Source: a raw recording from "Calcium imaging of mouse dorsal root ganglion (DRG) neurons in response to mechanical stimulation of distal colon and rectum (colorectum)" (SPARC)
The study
The authors keep mouse colorectum, spinal nerves and DRGs (T12 to S1) connected ex vivo in warm Krebs solution, stimulate the colorectum mechanically and then chemically, and map which DRG neurons respond.

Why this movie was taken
It is one of many recordings collected across ganglia, animals and stimuli, not chosen for its content. It shows the T12 DRG of a male mouse, 18.1 weeks, zymosan group. VGLUT2 sensory neurons express the calcium sensor GCaMP6f (brighter when calcium rises); only a small share of a ganglion's neurons serve the colon. The stimulus, read from the file name, is probably graded distension (15 to 60 mmHg); onset times are not recorded. Top: widefield fluorescence, reduced in size. Bottom: same field, aligned, each spot's rise over baseline relative to its surroundings (black none, white 4%), lightly smoothed in space and time. It hides field-wide changes; focus shifts, movement or debris can light it up, and rings or crescents when tissue shifts are probably dust. 175 frames, 0 to 34.8 s, one in 12 of 2100 kept, so brief events may be missed. Scale unknown; the record's pixel size and frame rate do not fit this file.

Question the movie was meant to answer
Do any neurons in this ganglion change calcium during the recording, and if so where and when?

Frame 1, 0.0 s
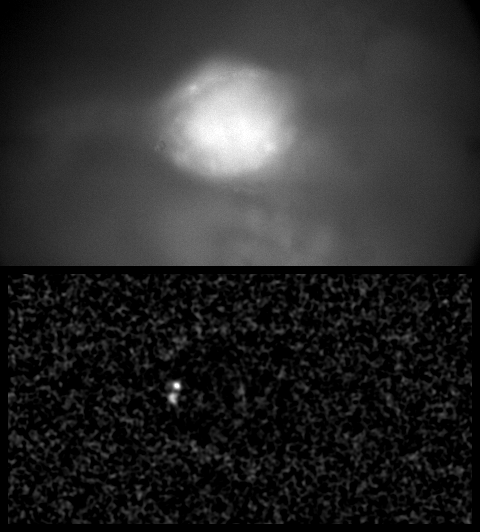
The T12 dorsal root ganglion holds the cell bodies of sensory neurons, each wrapped in satellite glia, with one axon that splits toward the periphery and the spinal cord. Most of its neurons serve skin, muscle and other tissue; a few reach the colorectum. When the gut wall stretches, mechanosensitive endings depolarise and send spikes to the ganglion. Spikes that invade a cell body open voltage-gated calcium channels, so GCaMP6f brightens quickly, then fades over a second or so as calcium is cleared. Zymosan, a yeast cell-wall irritant, is used in other work to sensitise colonic afferents. The recording probably asks which neurons respond to 15 to 60 mmHg distension.

At the start, the ganglion is a bright dome because many VGLUT2 neurons and their resting GCaMP6f signal overlap in widefield; few single somata can be picked out. Nearly all of it is locally quiet, but two adjacent spots just inside one lateral margin already stand above baseline. They may be two neurons with raised calcium, or parts of one, firing spontaneously or to a stimulus already under way. A speck of debris lies near that edge, so movement remains possible; a rise and decay in place would favour neurons.

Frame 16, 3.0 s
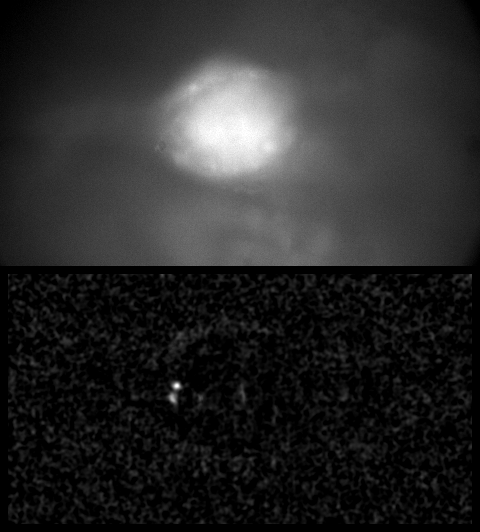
Two adjacent spots inside the ganglion's lateral margin stay raised for the whole 3 s, while no other soma shows a convincing rise. A single spike's GCaMP6f signal would have largely faded by now, so repeated firing is probably holding calcium entry ahead of its removal by pumps and mitochondria. In lumbosacral ganglia recorded this way, single-spike signals merge into a raised level by about 8 Hz (PMC6513768), although sparse sampling and smoothing would also hide separate spikes here. A slowly adapting afferent or ongoing discharge would fit, but without an onset neither can be tied to distension.

The spots do not behave alike: the upper one falls only slowly, while the lower strengthens until about 1 s and has then lost over a third of its signal by 3.0 s. This favours two sources over one cell, perhaps two neurons with different firing rates.

The ganglion lies practically still and its focus holds throughout, so movement cannot explain the lower spot's rise and fall; a real calcium change is the better reading. Faint arcs along the ganglion's edge and a thin fixed streak within it have no soma outline.

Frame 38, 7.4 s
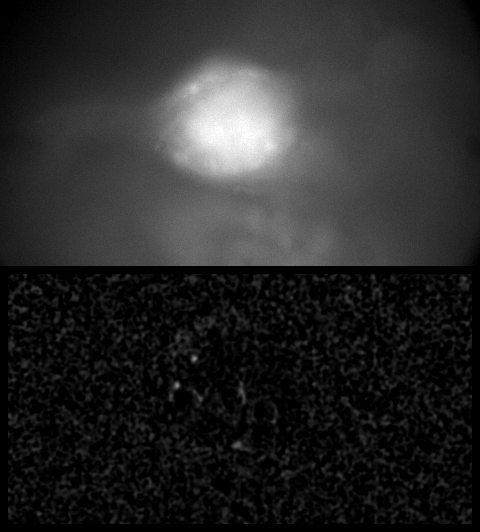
A third probable neuron, nearer the ganglion's upper margin, raises its calcium while the first pair quietens. Its compact spot climbs from about 4.8 s, is brightest from 6.0 to 6.6 s and has lost about two-fifths of that rise by 7.4 s, all in one place. A burst of spikes reaching that soma could produce this, with clearance taking over as it ends. Over the same seconds the lower spot of the pair fades almost to background and the upper one dims more slowly; such a gradual fall suits tapering discharge better than one spike.

A fourth rise begins at the ganglion's lower margin from about 6.8 s. It is still a smudge at 7.4 s and debris lies just outside that edge, so I hold it loosely for now.

The ganglion moves by only about a twentieth of a soma's width over these seconds. These opposite, staggered time courses therefore point to separate neurons, not to one shared displacement. Whether the sequence reflects different distension thresholds, adaptation or spontaneous firing is unknown. The diffuse haze along the upper margin has no soma outline and is not counted.

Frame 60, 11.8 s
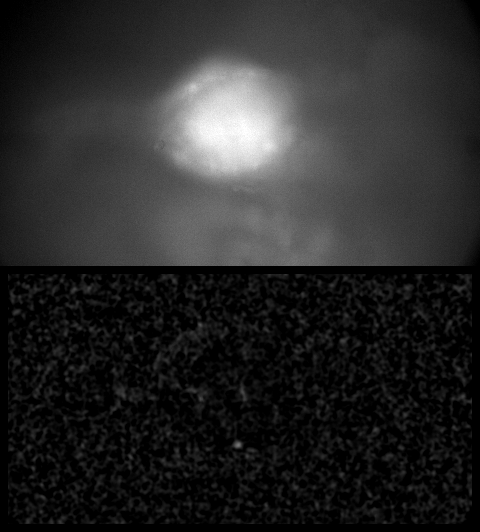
The two probable neurons near the lateral and upper margins lose their raised calcium, while a spot at the ganglion's lower margin becomes and stays active. The upper-margin cell falls from 7.4 s to almost nothing by 9.2 to 9.6 s, as expected if its burst ended and pumps cleared the calcium; its weak return at 11.0 s is close to flicker. The remaining cell of the lateral pair nearly disappears by 8.8 to 9.0 s, recovers to a second, smaller peak at about 10.0 to 10.4 s and is gone by 11.8 s, perhaps because it fired a second burst.

The lower-margin smudge I was unsure of has become compact, reached a plateau by about 8.4 s and held its place for over 3 s. The debris just outside that edge stays put meanwhile, so this is probably a fourth soma firing repeatedly.

The ganglion makes one small shift at about 8 s, roughly a tenth of a soma's width, and drifts by less than that afterwards. That is too little to make one compact spot vanish and return while another holds steady, so separate calcium changes remain the better reading. None can yet be tied to distension.

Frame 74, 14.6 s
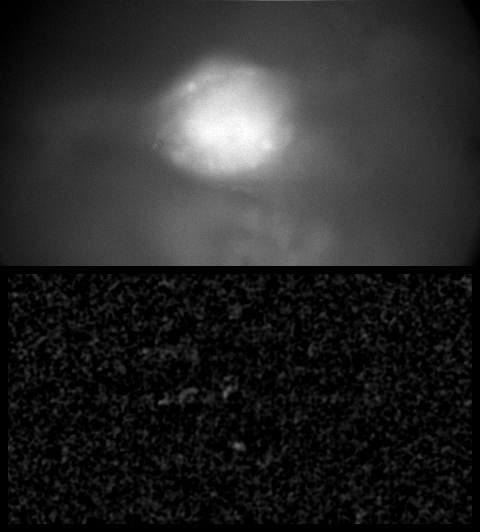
No new neuron convincingly raises its calcium over these 3 s, and the lateral pair and upper-margin cell stay near baseline. Firing in those cells has probably stopped or become too sparse to keep calcium raised against clearance. Silence alone cannot separate adaptation, the end of a stimulus and a pause in spontaneous discharge.

The probable soma at the lower margin stays raised throughout, with a dip and a blurred outline at about 14.2 s and most of its strength back at 14.6 s. The blur coincides with the ganglion starting to slide sideways, and the spot keeps its place in the tissue as the ganglion moves. The nearby debris also rides with the ganglion without changing shape. That fits a soma held at raised calcium by continued firing, now for about 7 s, better than drifting debris.

The crescents strengthening across the ganglion's middle from 13.6 s are probably dust, since they change shape and position as the tissue moves; the earlier streak there probably is too.

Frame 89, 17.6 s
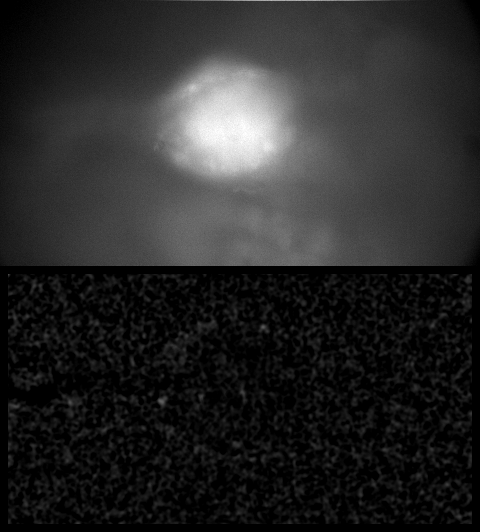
No new soma shows a convincing calcium rise in these 3 s; the one continuing signal, at the lower margin, now ends. That spot stays near its earlier strength until about 16.6 s, while the ganglion drifts a further quarter of a soma's width, then drops to about half by 17.2 s and is faint at 17.6 s. It keeps its place in the tissue, and the debris outside that edge neither moves against the ganglion nor changes outline, so a neuron whose firing slowed after about 10 s, letting pumps clear its calcium, remains the better reading. The last part of the fall overlaps a tissue shift. The lateral pair and upper-margin cell remain near baseline.

The ganglion drifts sideways, toward its lateral debris, until about 17.0 s and snaps most of the way back by 17.4 s. The mid-ganglion crescents follow it, strongest from about 15.6 to 16.8 s and nearly gone by 17.6 s, which supports dust. Perfusion or a pull through the attached nerve from the moving colon could shift the ganglion, but neither is visible.

A compact spot beside the lateral debris at 17.6 s is too brief and too near the flicker of this dim margin to call a neuron.

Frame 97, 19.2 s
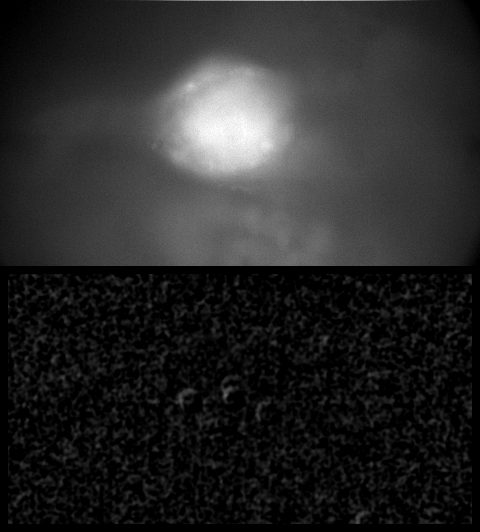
The ganglion's neurons give no convincing new calcium rise here, and the lateral pair and upper-margin cell stay near baseline. They have now been quiet for over 7 s, so any earlier discharge has not resumed strongly enough to hold calcium up. Brief single spikes could still be missed. The last trace of the lower-margin cell's signal fades by about 18.6 s, mostly while the ganglion lies nearly still, as expected if clearance is finishing after its firing stopped.

The ganglion then moves sideways again, toward its lateral debris, between 18.6 and 19.2 s. Three crescents appear across its middle at 19.0 s and sharpen by 19.2 s, all bright on the same side and dark on the other, with a similar one well outside the ganglion. Neurons would not share one orientation or lie beyond the tissue, so this strengthens the dust reading. The repeated shifts could come from perfusion or from tugging along the nerve.

The compact spot near the lateral debris is lost by 18.2 s, returns at 18.6 s and is gone at 19.0 s. Two short bursts could do this, but it is hardly stronger than the flicker of this dim margin, so I do not count it.

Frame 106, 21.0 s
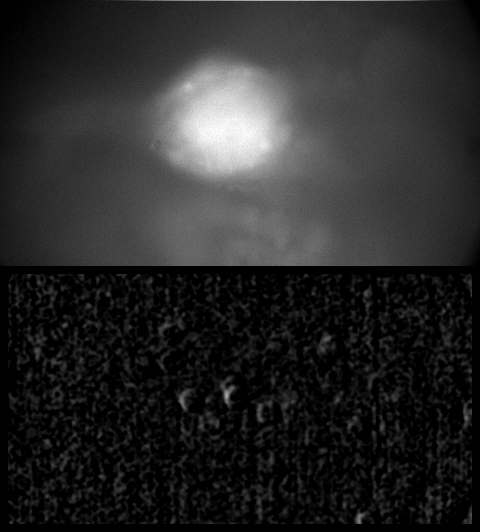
No neuron shows a convincing calcium rise in these 1.8 s, and the lateral pair and upper-margin cell stay near baseline, now for about 9 s. Any firing in them is still too sparse to outpace calcium clearance, or has stopped.

The ganglion keeps shifting toward its lateral debris and does not swing back. The mid-ganglion crescents strengthen with it until about 20.8 s, each still bright on one side and dark on the other. More partial rings appear well outside the ganglion by 20.4 to 21.0 s, alongside faint vertical camera striping, so displacement explains the pattern better than excitation. A slow pull along the nerve or settling tissue could hold the ganglion there, but neither is visible.

A faint round patch below the two lateral crescents persists from 19.6 s. A weakly active soma is possible, but its ring-like outline at 20.0 to 20.4 s and its growth with the shift favour dust.

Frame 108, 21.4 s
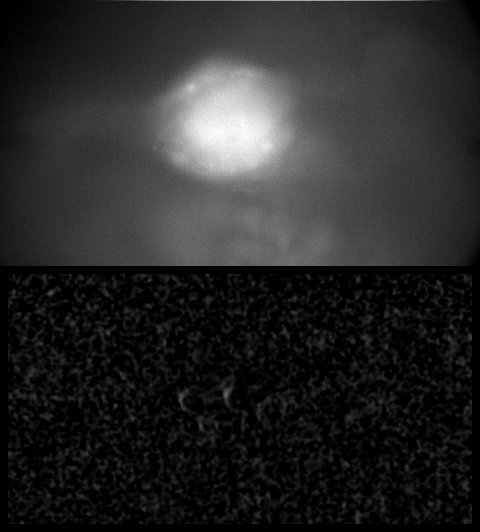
No neuron shows a convincing calcium rise in these 0.4 s, and the lateral pair and upper-margin cell remain near baseline. The interval is too short to say more about their silence.

The ganglion itself moves back, away from the side of its lateral debris, mostly between 21.2 and 21.4 s; its bright marginal patch and the debris shift together. The mid-ganglion crescents thin and dim in the same step, while the partial rings outside the tissue and the vertical striping nearly vanish. GCaMP6f can lose much of a brief signal in a few hundred milliseconds, but calcium clearance would not erase marks beyond the ganglion at the same moment, so its return toward the baseline position explains the change better. The round patch below the lateral crescents also breaks into thin edges, which further favours dust over a weakly active soma.

This quick return makes settling tissue, which I suggested at 21.0 s, less likely; a released pull on the nerve or a perfusion pulse would fit, but neither is visible.

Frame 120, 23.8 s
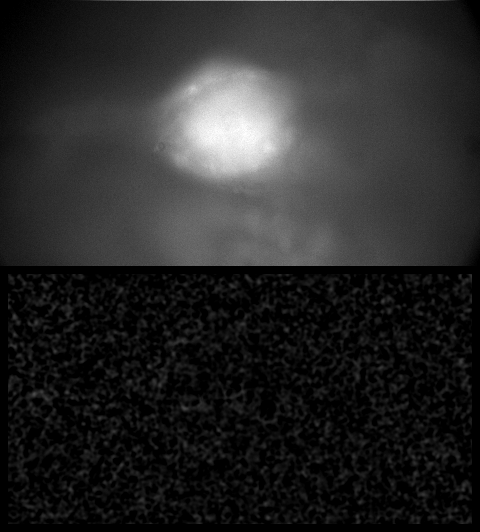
No neuron shows a convincing calcium rise over these 2.4 s. The lateral pair and upper-margin cell stay near baseline, as they have since about 11.8 s. The reading is cleanest at 23.8 s, when almost no movement pattern remains to hide a soma, so sustained firing strong enough to hold calcium up is unlikely in resolvable cells. Single spikes, or activity deep in the bright dome, could still be missed.

The ganglion's return, which began at 21.2 s, was only partial. The mid-ganglion crescents persist with little change until 23.4 s, then vanish by 23.8 s as the bright marginal patch and the debris shift slightly farther the same way. Two neurons ending their discharge together could also go dark, but crescents lost in step with a tissue shift fit dust better. This halting return probably reflects a pull on the nerve easing in stages, or perfusion; neither is visible.

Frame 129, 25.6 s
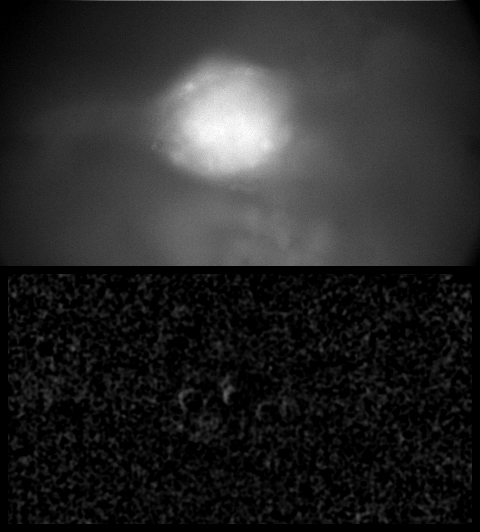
No neuron shows a convincing calcium rise, and the lateral pair and upper-margin cell stay near baseline. The map is almost free of movement pattern until about 24.8 s, so about a second more of clear view argues against sustained firing in resolvable somata. A faint haze near the upper margin at 24.0 to 24.4 s is too weak and spread out to be one soma.

A small spot beside the lateral debris appears at 25.0 to 25.2 s and is gone by 25.6 s, at the same place as the doubtful 17.6 s spot. A brief burst in one dim neuron could do this, but it barely exceeds the flicker of that dim margin, so it stays uncounted.

The ganglion then jumps toward that debris between 25.4 and 25.6 s, carrying its bright marginal patch with it. The mid-ganglion crescents and the round patch below them reappear together in that step. Several neurons would hardly start in unison with each shift, so this repeat strengthens the dust reading for all of them. A renewed tug along the nerve or a perfusion pulse could move the ganglion; neither is visible.

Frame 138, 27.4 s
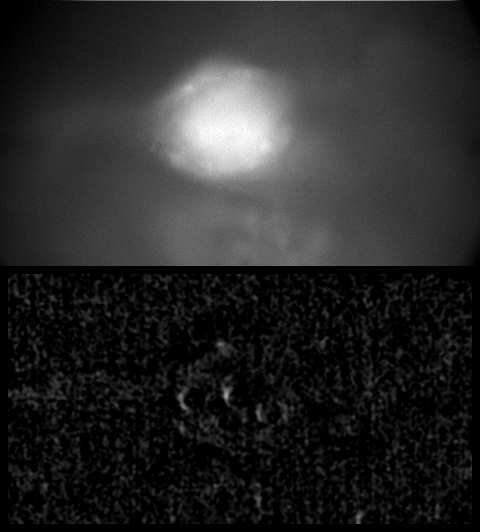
One possible neuron on the ganglion's upper margin raises its calcium, the first candidate rise inside the ganglion for many seconds. Its compact spot is weak at 26.0 s, strongest around 26.4 to 26.8 s and only a little lower through 27.4 s, without moving. A burst of spikes could load the soma with calcium over a few hundred milliseconds, with slower firing then holding part of the rise. It is not the upper-margin cell seen at 6 to 7 s, whose site stays near baseline; this one lies about four soma widths farther along the margin.

The ganglion is still displaced, which keeps this tentative. The mid-ganglion crescents strengthen through 27.4 s, another mark persists well outside the tissue, and haze lines the upper margin. Against a pure movement effect, the spot is round rather than crescent-shaped, and it levels off while the displacement and the crescents still grow. A decay with the ganglion at rest would favour a neuron; neither reading ties it to distension.

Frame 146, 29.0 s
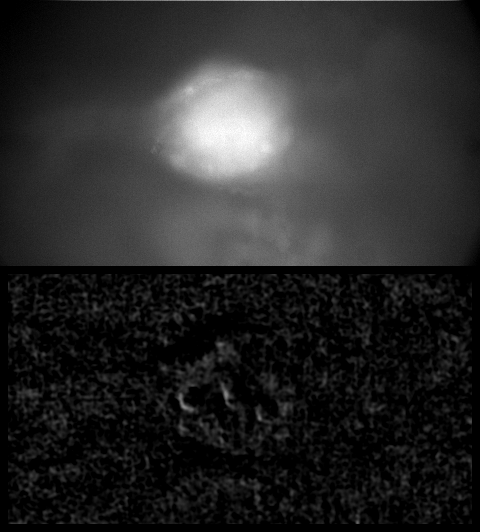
No neuron newly and convincingly raises its calcium in these 1.6 s, but the possible neuron that appeared on the upper margin at 26 s holds its signal almost level. Its spot stays compact and fixed in the tissue at roughly nine-tenths of its peak, even as haze builds beneath it along that margin by 29.0 s. Repeated spikes could keep calcium entry level with clearance. The haze itself has no soma outline, and a dark band deepens just outside the same edge. That pairing is what a displaced bright margin would give, and other marginal patches brighten with the slide, so the spot's persistence alone proves little; that it does not grow with them mildly favours a neuron.

The ganglion changes direction, sliding toward its lower margin, most clearly by 28.8 to 29.0 s, while its bright marginal patch moves with it. The mid-ganglion crescents turn together, brightening toward their lower sides, as marks fixed in the optics would, and the mark outside the tissue fades. The cause, perhaps perfusion or nerve tension, is not visible. The lateral pair shows no recognisable return.

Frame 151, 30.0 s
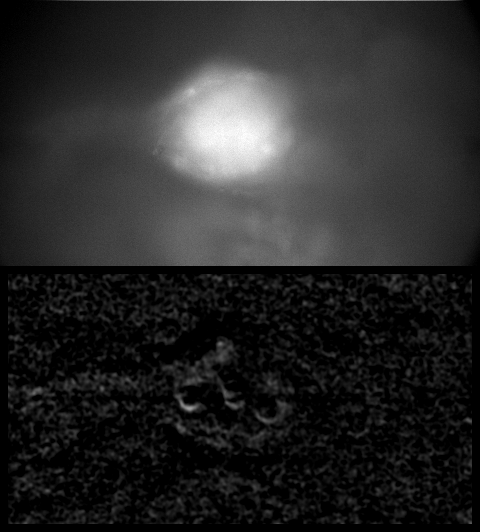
No neuron gives a convincing new calcium rise in this second; the ganglion instead continues its slide toward its lower margin and slightly away from the side of the lateral debris, carrying the bright marginal patch with it. The mid-ganglion crescents turn further into cups that are bright below, as dust would when the shift changes direction.

A faint band beside the ganglion strengthens from 29.2 s and holds from about 29.6 s. It follows a dim strand that is probably the attached nerve or root. Axons expressing GCaMP6f could brighten during a volley, but the band builds in step with the shift and no resolvable soma rises with it, so the strand moving with the ganglion is likelier. That fits nerve tension or perfusion without separating them.

The possible neuron on the upper margin keeps a small spot above the haze, raised now for over 3 s. It stays at the same place in the tissue and at a level strength while the ganglion slides, which dust in the optics would not do. Repeated firing could sustain it, though the displaced margin still leaves a movement contribution possible.

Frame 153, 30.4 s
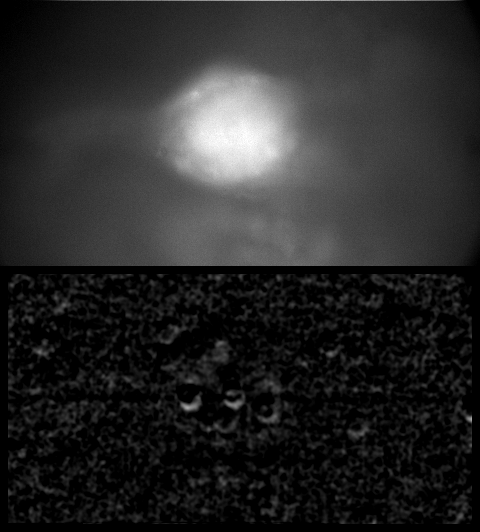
No neuron gives a convincing new calcium rise in these 0.4 s; the ganglion instead jumps away from the side of its lateral debris and, almost as far, toward its lower margin, mostly between 30.2 and 30.4 s, with its bright marginal patch and the debris moving together. The mid-ganglion crescents thicken into cups that are dark above and bright below, and small marks appear beyond the tissue on both sides, so displacement across fixed dust again explains them better than firing.

The band along the probable nerve or root is still present at 30.2 s and mostly gone by 30.4 s. Axonal calcium could fall after a volley, but loss in the same step as the jump favours the strand having moved.

The possible neuron on the upper margin loses its sharp outline in the jump, but its signal stays close to its earlier strength and at the same place in the tissue. Camera-fixed dust would have been left behind by so large a step, which leaves a soma still raised in calcium, or margin haze, as the choices. A tug along the nerve or a perfusion pulse remains a guess for the jump.

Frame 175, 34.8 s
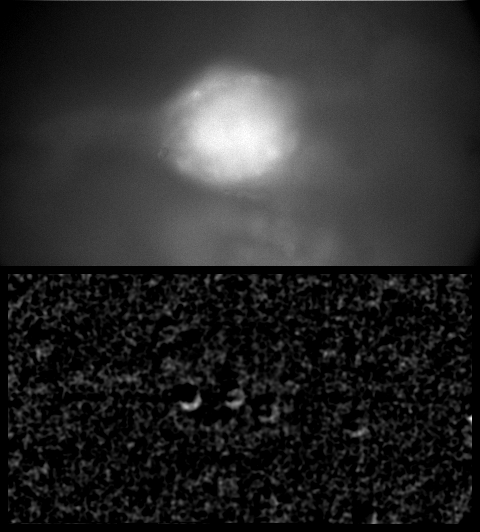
No neuron gives a convincing new calcium rise in these last 4.4 s, but the possible neuron on the upper margin loses its calcium signal. Its spot is still near full strength at about 31.0 s, falls to about half by 32.2 s and is down to roughly a third by 34 s. The ganglion stays almost parked meanwhile, and the mid-ganglion crescents keep their place and strength, as dust under a resting ganglion would. A patch of the lower margin lit by the displacement also holds level after 31 s. A fade of this one spot alone therefore fits a soma clearing calcium after its firing stopped better than movement. Its soma outline was never clean here, so I call it probable at best.

A faint band along the probable nerve returns and builds slowly to about 34.4 s. With no soma rising alongside, slow displacement remains likelier than an axonal volley. The lateral pair shows no recognisable return.

Over the recording, the best neuronal candidates are the lateral pair, the first upper-margin cell and the lower-margin cell of the first 18 s, followed by this weaker one from 26 s. None is tied to distension.

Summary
The T12 ganglion houses sensory neuron cell bodies, each with one axon linking periphery and spinal cord. Spikes invading a soma open calcium channels, so GCaMP6f brightens; pumps and mitochondria then clear the calcium. Colonic afferents are probably few among many neurons serving other tissues.

Most of the ganglion showed no local calcium rise. Two adjacent probable neurons inside the lateral margin were already raised at 0 s. The lower had faded nearly to background by 7.4 s; the other nearly disappeared by 8.8 s, recovered at about 10 s and was gone by 11.8 s. An upper-margin cell rose from about 4.8 s, peaked at 6.0 to 6.6 s and was almost gone by 9.6 s. A lower-margin cell rose from about 6.8 s, held until about 16.6 s and was gone by about 18.6 s. A different, weaker upper-margin spot rose at 26 s, held to about 31 s and faded. Repeated firing that then stopped could explain these courses. From about 13.6 s the ganglion shifted repeatedly, and the mid-ganglion crescents changed with it, as dust would.

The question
Yes, probably: four neurons changed calcium, and a fifth may have. The lateral pair (from 0 s, lost by 11.8 s) and first upper-margin cell (about 5 to 9 s) are the strongest, because their main changes came while the ganglion was almost still and in steady focus. The lower-margin cell (about 7 to 18 s) is nearly as good: it rose before the large shifts and kept its place in the tissue through them. The 26 to 32 s spot rose on a displaced margin, so it is weaker, but it faded while the ganglion was parked. Frames at 21.4, 27.4 and 34.8 s also show crescents from displacement, which are not cells. The pair's onset was missed, and without stimulus times no rise can be tied to distension. Brief spikes, deep cells and field-wide changes could be missed.

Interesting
First, the adjacent lateral cells were active together but declined differently. They could be neighbours with separate inputs, or neurons interacting through satellite glia, whose gap-junction coupling increases after colonic inflammation (PMC4602093). Confidence is good for two cells, low for coupling. Full-rate confocal imaging with gap-junction block, against vehicle-treated mice, would test this.

Second, the cells were active in turn, each for several seconds. This could be different thresholds or adaptation during stepped distension, or unrelated spontaneous discharge. In this ganglion's mucosal-shear recording the same sites show no comparable rise; muscular afferents respond to distension but not shear in lumbosacral ganglia (PMC6513768), so that class is possible, not shown. Synchronised pressure records, an unstimulated baseline and repeated distensions would separate these.

Third, the ganglion moved in steps, returning at 17.2 to 17.4 s, 21.2 to 21.4 s and 23.6 to 23.8 s and jumping at 25.4 to 25.6 s and 30.2 to 30.4 s. It hardly moved in its shear recording. The colon may pull through the nerve, and such tension might itself excite axons. The movement is certain, its cause a guess. Tracking it against pressure and perfusion, then slackening or pinning the nerve, would test this.

